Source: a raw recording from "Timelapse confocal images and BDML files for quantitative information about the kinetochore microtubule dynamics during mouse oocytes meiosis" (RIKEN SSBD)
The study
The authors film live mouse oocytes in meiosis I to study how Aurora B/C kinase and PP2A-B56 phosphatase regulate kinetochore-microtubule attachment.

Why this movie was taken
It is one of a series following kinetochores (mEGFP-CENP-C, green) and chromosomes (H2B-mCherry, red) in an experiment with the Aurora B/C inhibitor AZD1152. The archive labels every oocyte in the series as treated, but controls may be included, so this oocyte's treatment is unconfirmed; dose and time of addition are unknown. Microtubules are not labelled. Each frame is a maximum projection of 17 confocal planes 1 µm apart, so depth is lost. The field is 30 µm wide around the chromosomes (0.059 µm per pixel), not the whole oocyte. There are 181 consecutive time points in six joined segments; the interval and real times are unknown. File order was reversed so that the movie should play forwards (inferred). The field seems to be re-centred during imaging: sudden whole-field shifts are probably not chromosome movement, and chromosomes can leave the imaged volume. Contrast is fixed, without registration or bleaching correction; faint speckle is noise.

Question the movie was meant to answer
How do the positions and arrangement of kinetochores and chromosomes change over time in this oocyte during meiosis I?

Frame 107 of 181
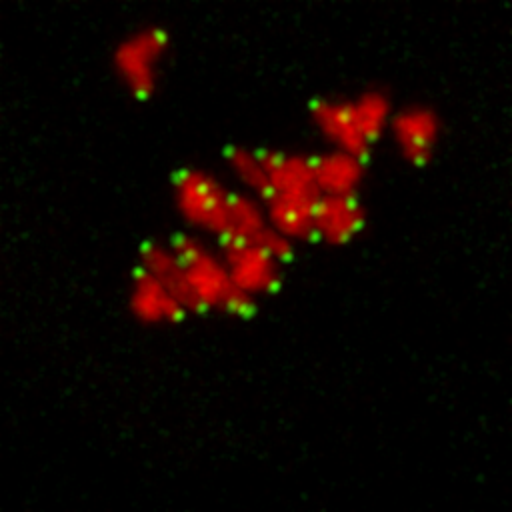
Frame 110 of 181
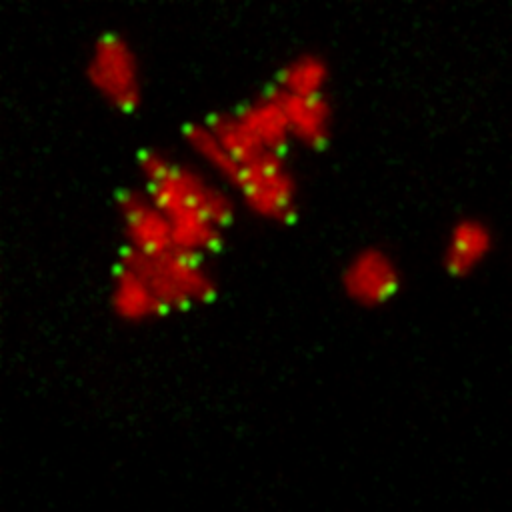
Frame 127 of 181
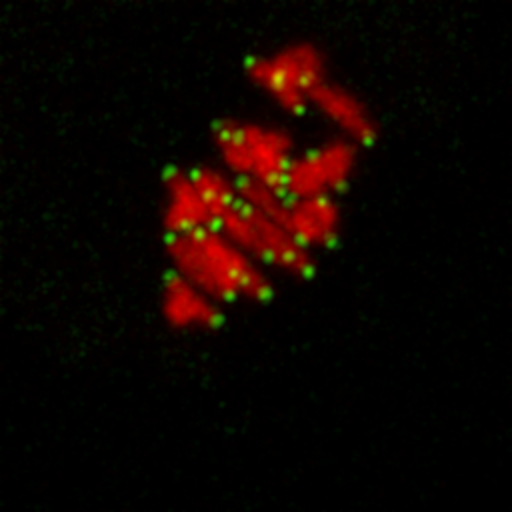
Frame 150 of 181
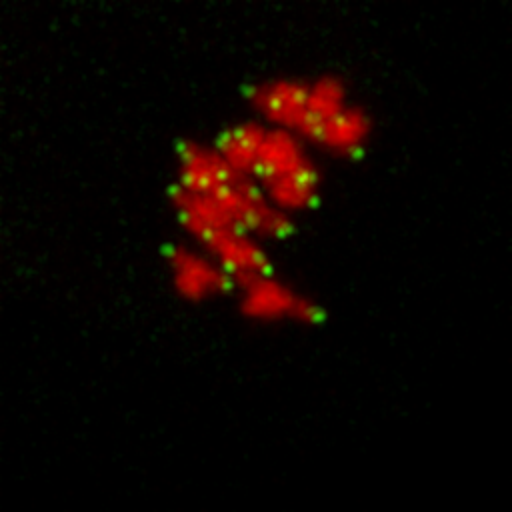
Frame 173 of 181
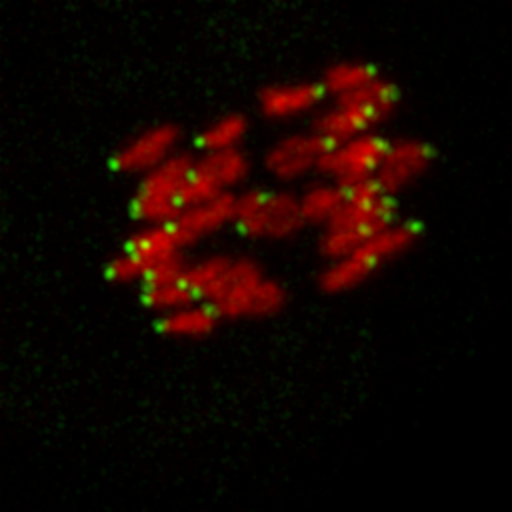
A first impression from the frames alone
One misattached bivalent appears to shuttle from one half-spindle to the other and back before joining the band. Seen: a one-sided bivalent beside one pole side (124) merges with the band's end (127). A similar one then stands on the opposite side (129, still beyond the end at 134). One is back on the original side by 139, with its CENP-C foci spreading along the spindle axis, and it joins by 145-150. Known: syntelic bivalents can be released and re-oriented, and Aurora B/C promotes release. Inference: full side-switching suggests complete detachment and capture by alternate poles, rather than one homologue simply gaining the opposite pole. If this oocyte really is AZD1152-treated, such repeated release would be unexpected under strong inhibition. The overlaps leave identity uncertain, because a bivalent from the band could have been swapped for the outlier.

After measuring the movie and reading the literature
A chromosome pair repeatedly crosses the egg's spindle
In one live mouse egg cell, what is probably a single paired chromosome passed from one side of the row of aligned chromosomes to the other and back, with both of its attachment points on one side, before it turned to face both ways and joined the row.

What could not be tested comes first: 3D identity, microtubules, poles and drug status are all missing from this maximum projection, and other oocytes were only sampled. The claim is about one bivalent in 1 of 4 oocytes.

Late in meiosis I, when most bivalents form a plate, one stays outside it. The first reader saw it change sides and asked whether it was the same one. Frame by frame, the movement is there. The bivalent approaches from the right (124-126), passes the plate's upper end (127), stands on the left (128-133), returns across the end (134-135) and is on the right again at 136. Its position along the spindle axis changes sign twice: +6.1, down to -9.7, then +4.6 um. The axis of the plate, measured separately, gives the same signs.

Identity is the weak point: the bivalent is merged at 126, 127 and 135. Its chromatin signal matches across the gaps (226 then 234; 227 then 222), and the nearest swap candidate measures about 280. However, some values (205-215) overlap those of another bivalent. In frame 127 the foci can be assigned by eye to the top bivalent, the arc bivalent and one extra close pair. One bivalent crossing twice is likely, about 0.65. An earlier crossing at 103-108 probably belongs to it too.

Could the projection have made this? Not by splice or drift: landmarks hold and frame differences are ordinary. But every pass lies beyond the plate's end, so movement over the spindle surface, out of the image plane, may exaggerate the crossing, and a hidden swap cannot be excluded.

Both homologues' kinetochores lie on one side of the chromatin until about 137, then spread, and the bivalent joins by 145-150. This fits late correction of a co-oriented bivalent. Against the stronger reading, the foci point mostly along the plate, not at a pole. Complete detachment and capture by alternate poles is not shown; sliding along microtubule sides would look the same. A paradox under Aurora B/C inhibition is not shown either, because treatment is unconfirmed.

In three other movies no comparable two-way crossing was noticed, but sampling was too sparse to rule it out.

The nearest paper opened describes unlinked chromosomes crossing half-spindles in fly oocytes with same-facing centromeres. Aurora-dependent bivalent rotation is known in mouse oocytes, and oscillation between poles during correction is reviewed. What is left is one example in a chiasmate mouse bivalent. The two key mouse papers (Kitajima 2011; Yoshida 2015) could not be read, so even that may already be in print.

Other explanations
1) Swap with a bivalent from the band at 126-127 or 135: about 0.15. For: projection, merged frames, some mass values overlap other bivalents. Against: top bivalent's mass is 274-286; top and arc bivalents stay traceable; one bivalent would have to bi-orient and another lose orientation in about one frame.
2) Circling over the spindle surface, or tilt, so that the sign change is exaggerated by projection: about 0.15. For: every pass is beyond the plate's upper end (lateral +4 to +13 um), axis readings vary by 39-58 degrees, foci offset mostly lateral. Against: corner bivalent and long-bivalent direction do not swap sides.
3) Lateral transport on microtubules instead of release and recapture: a mechanism within the main explanation; not separable without labelled microtubules.
4) Splice, repeated frames or re-centring: below 0.05 (stable landmarks).

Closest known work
Nearest opened: PMC2615114. Live Drosophila oocytes: achiasmate X chromosomes cross between half-spindles, and on the same half their centromeres face the same way. Same: crossing with same-facing centromeres before reorientation. Differs: fly, unlinked homologs. Left as new: at most one chiasmate bivalent doing this in one mouse oocyte.
PMC6063951 (opened): mouse oocytes, a marked bivalent rotates at 2-6 h after NEBD, Aurora B/C dependent, and it cites frequent reorientations. No shuttle between half-spindles in the passages read.
PMC8003821 (opened): review; chromosomes oscillate between spindle poles during attachment elimination, by lateral motors or end-on dynamics. Centred on fission yeast.
PMC7363986 (opened): summarises error-prone attachment in mouse meiosis I; no such tracks in the passages read.
PMC12457643 (opened): same laboratory as the likely source; congression along the spindle surface, then stretching; no shuttle in the passages read.
PMC8061696 (abstract only): centromere oscillation and error elimination in fission yeast.
Kitajima et al. 2011 Cell, the likeliest place for similar tracks, was not found or read.

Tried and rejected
Structure-tensor axis: noisy (coherence 0.03-0.33, one reading of -82 degrees at frame 143), so signs were checked against band PCA. Automatic focus pairing within 32 px: unreliable at 131-133 and 135 (separations 1.4-1.85 um may include a neighbour's focus) and where foci fuse; checked by eye. Reading the change of foci direction at 115-118 as release from the right pole: rejected as proof, since the bivalent may have swung round that pole. Pole position from foci facing each other at 113-114: suggestive only. Splice or drift: rejected on frame differences and landmarks.

